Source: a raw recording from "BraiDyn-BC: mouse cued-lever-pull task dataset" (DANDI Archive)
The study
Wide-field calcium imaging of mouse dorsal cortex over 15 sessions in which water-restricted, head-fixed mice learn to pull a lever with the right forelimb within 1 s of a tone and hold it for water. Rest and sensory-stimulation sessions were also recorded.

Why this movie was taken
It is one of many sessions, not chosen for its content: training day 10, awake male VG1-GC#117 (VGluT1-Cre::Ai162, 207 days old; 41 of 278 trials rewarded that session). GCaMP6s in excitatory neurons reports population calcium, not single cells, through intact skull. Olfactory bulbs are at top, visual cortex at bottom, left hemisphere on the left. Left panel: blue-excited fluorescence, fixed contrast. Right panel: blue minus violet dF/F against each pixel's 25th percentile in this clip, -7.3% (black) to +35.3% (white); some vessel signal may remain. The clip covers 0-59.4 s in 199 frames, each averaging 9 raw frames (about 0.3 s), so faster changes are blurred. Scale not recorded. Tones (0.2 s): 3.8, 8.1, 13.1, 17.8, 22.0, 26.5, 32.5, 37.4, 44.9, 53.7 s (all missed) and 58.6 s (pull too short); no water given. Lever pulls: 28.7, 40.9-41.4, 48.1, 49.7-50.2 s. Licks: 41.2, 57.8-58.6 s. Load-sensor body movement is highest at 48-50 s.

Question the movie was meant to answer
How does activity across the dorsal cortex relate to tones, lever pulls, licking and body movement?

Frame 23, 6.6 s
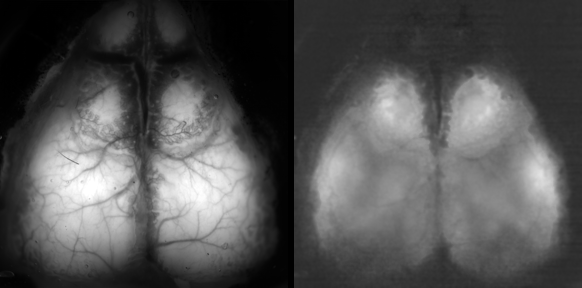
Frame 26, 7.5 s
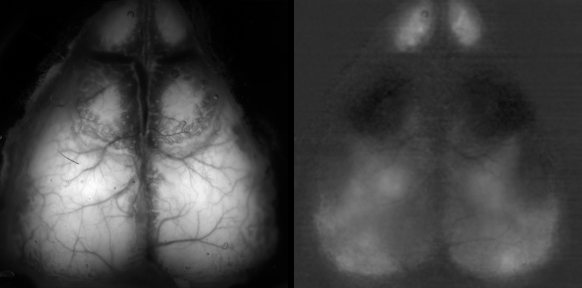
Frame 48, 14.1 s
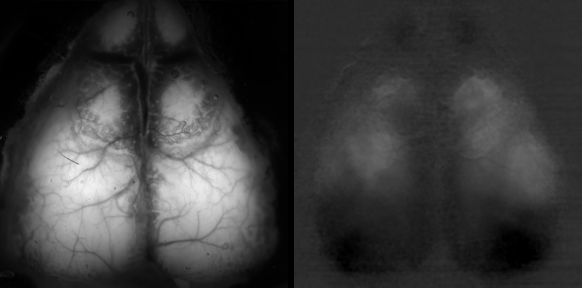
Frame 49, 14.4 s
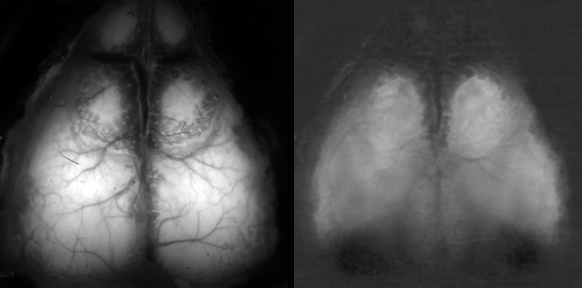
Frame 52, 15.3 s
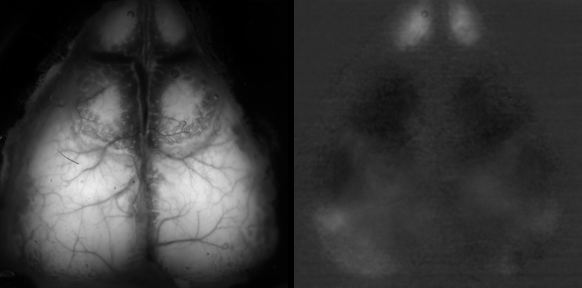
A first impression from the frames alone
Irregular, near-synchronous bilateral surges with no fixed relation to tones, pulls or licks. Seen: the same frontal-lateral territory flares on both sides at 6.6, 14.4, 23.7, 30.9, 51.3 and 58.8 s, with smaller events at 0.6-0.9, 2.7 and 43.2 s. Rise and most of the fall usually take under 1 s, and a frontal-lateral low often follows. The 23.7 s event passes the top of the scale in frontal cores from a state that was quiet elsewhere 0.3 s earlier. Known: brief whole-cortex events occur with arousal or whisking, and large synchronous interictal-like events have been reported in some GCaMP6 lines, mostly of other genotypes (PMC5604087). Inference: this mouse may have an arousal or whisking rhythm, or a line- or animal-specific hyperexcitability that would affect how its sessions are used. The movie cannot separate these.

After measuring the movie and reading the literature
Brief two-sided cortical flashes recur in one mouse
In three one-minute clips from one mouse, the front and sides of both halves of the cortex flashed together 13 times, each for about a second or less, while three other mice showed none by the same measure; whether this is normal arousal or movement, or an effect of the calcium-sensor genes, is untested.

The tests that would settle the cause could not be run: there was no pupil or whisker video, no LFP and no full-rate recording. What follows separates what is seen from what is guessed.

Seen: in one mouse, frontal cortex and a lateral strip, probably whisker somatosensory, flare together on both sides. By one criterion there are 13 such surges in three one-minute clips: seven here, four at rest on day 1 and two on day 6. The three other mice show none at the same ROI, and 0-1 across twelve ROI placements. Scaled to frame-to-frame noise, two of those mice have up to one comparable event, and each mouse differs in age, sex or engagement, so this contrast between one mouse and three is a lead.

The five large surges here raise frontal fluorescence to 19-33% and last 0.5-0.9 s. Blue light alone shows them and residual motion is under 0.2 pixel. Averaging to 0.3 s could widen or merge flashes but not create them. The first reader's account needs correcting: the 23.7 s event grew from territory already active, and the 58.8 s event is a slower lateral rise after licks.

Tones are followed by a surge no more often than chance (3 of 11 within 2 s). No surge coincides with a pull here; four of six do in the mouse's other clips, not above chance. These are weak negatives.

Guessed: surges may mark changes of arousal. Four of five large surges are followed within 0.6 s by a rise in the olfactory bulbs (p=0.01), which the authors say follow the pupil in an example session. But I built that test on those events. The eight remaining sharp surges do not support it (2-4 of 8, p=0.12-0.61), and in two of the four cases the bulb was already rising. I keep normal arousal-related activity first, at only 0.50.

The main rival, about 0.30, is interictal-like activity. Territory, symmetry, size and rate resemble Steinmetz et al. (PMC5604087), and two near-identical flashes 1.5 s apart at rest are striking. Against it, sizes are graded, at least one event ramps, and map similarity is partly generic (random r reaches 0.84). A separate cluster is neither shown nor excluded. The source paper says its animals lack such activity, in a figure I could not see. Ai162 is absent from Steinmetz's table.

The existing 30 Hz sessions and videos of this mouse would test both readings.

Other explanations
1. Interictal-like aberrant activity in this animal, about 0.30. FOR: bilateral, antero-lateral, >10% dF/F, 5-7 per minute here (0.08-0.12 per s), often sparing visual cortex, as in PMC5604087. 13 sharp surges in 3 of 3 clips of this mouse against 0 of 3 other mice at the same ROI. Two near-identical flashes from a dark background 1.5 s apart at rest (map r=0.91), and maps alike across days (23.7 s against rest 12.3 s, r=0.92), resembling the mean day-6 pull map less (r=0.09-0.61). AGAINST: no demonstrable separate cluster; among 53 pooled peaks from this mouse one and two components fit equally (BIC 170.9 and 170.4), so this is uninformative rather than negative. Variable amplitude and a ramp. Map similarity is partly generic: random frame changes reach r=0.84 at the 95th percentile. The authors deny such activity in their animals.

2. Uninstrumented movement (twitch, grooming, whisking bout, startle), about 0.17. FOR: 4 of 6 sharp surges in the same mouse's other clips are within 0.6 s of a pull onset. AGAINST: not above chance, and 0 of 7 here; untested on video.

3. Optical or processing artefact, about 0.02.

4. Tone response, about 0.01.

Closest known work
Nearest, opened: PMC5604087. Same: brief, large, bilateral, antero-lateral wide-field events, >10% dF/F, >0.1 Hz. Differs: confirmed by LFP; mostly Emx1-Cre;Ai93, with Slc17a7-Cre;Camk2a-tTA;Ai93 1 of 5 and Slc17a7-Cre;Ai95 0 of 7; Ai162 is not in its incidence table; events form a distinct prominence-width cluster. Left as new: similar-looking flashes in one VGluT1-Cre::Ai162 mouse, of unknown cause.
Opened: PMC12307678, same data; states no aberrant events; bulb tracks pupil.
Abstract only, not opened: PMC6510533 (spontaneous wide-field fluctuations largely bilateral); PMC5196025 (whisker motor cortex at whisking initiation); PMC9512619 (fidgets broadcast to visual cortex).
PMC13738511: opened, but only an abstract-length text was available; rest-derived rotations predict cued pulls; different event.
PMC6086366 (Daigle 2018, Ai162): not in the open collection, not read.

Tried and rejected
Motion (<=0.18 px, control recovered). Subtraction artefact. ROI choice as source of the between-mouse contrast (12 ROIs). Tone, pull and body-movement locking (none above chance). Any bulb transition within 1.5 s, either direction: 5 of 5, but p=0.35. Mean bulb change around sharp surges: p=0.09 here, 0.43 at rest. Bulb crossing on surges not used to devise the test: p=0.12-0.61, although the same measure finds day-6 pulls (12-15 of 17, p=0.010-0.015). Separate cluster: undecided. Unique spatial signature: not shown. Uniqueness by noise-scaled jump: not upheld.

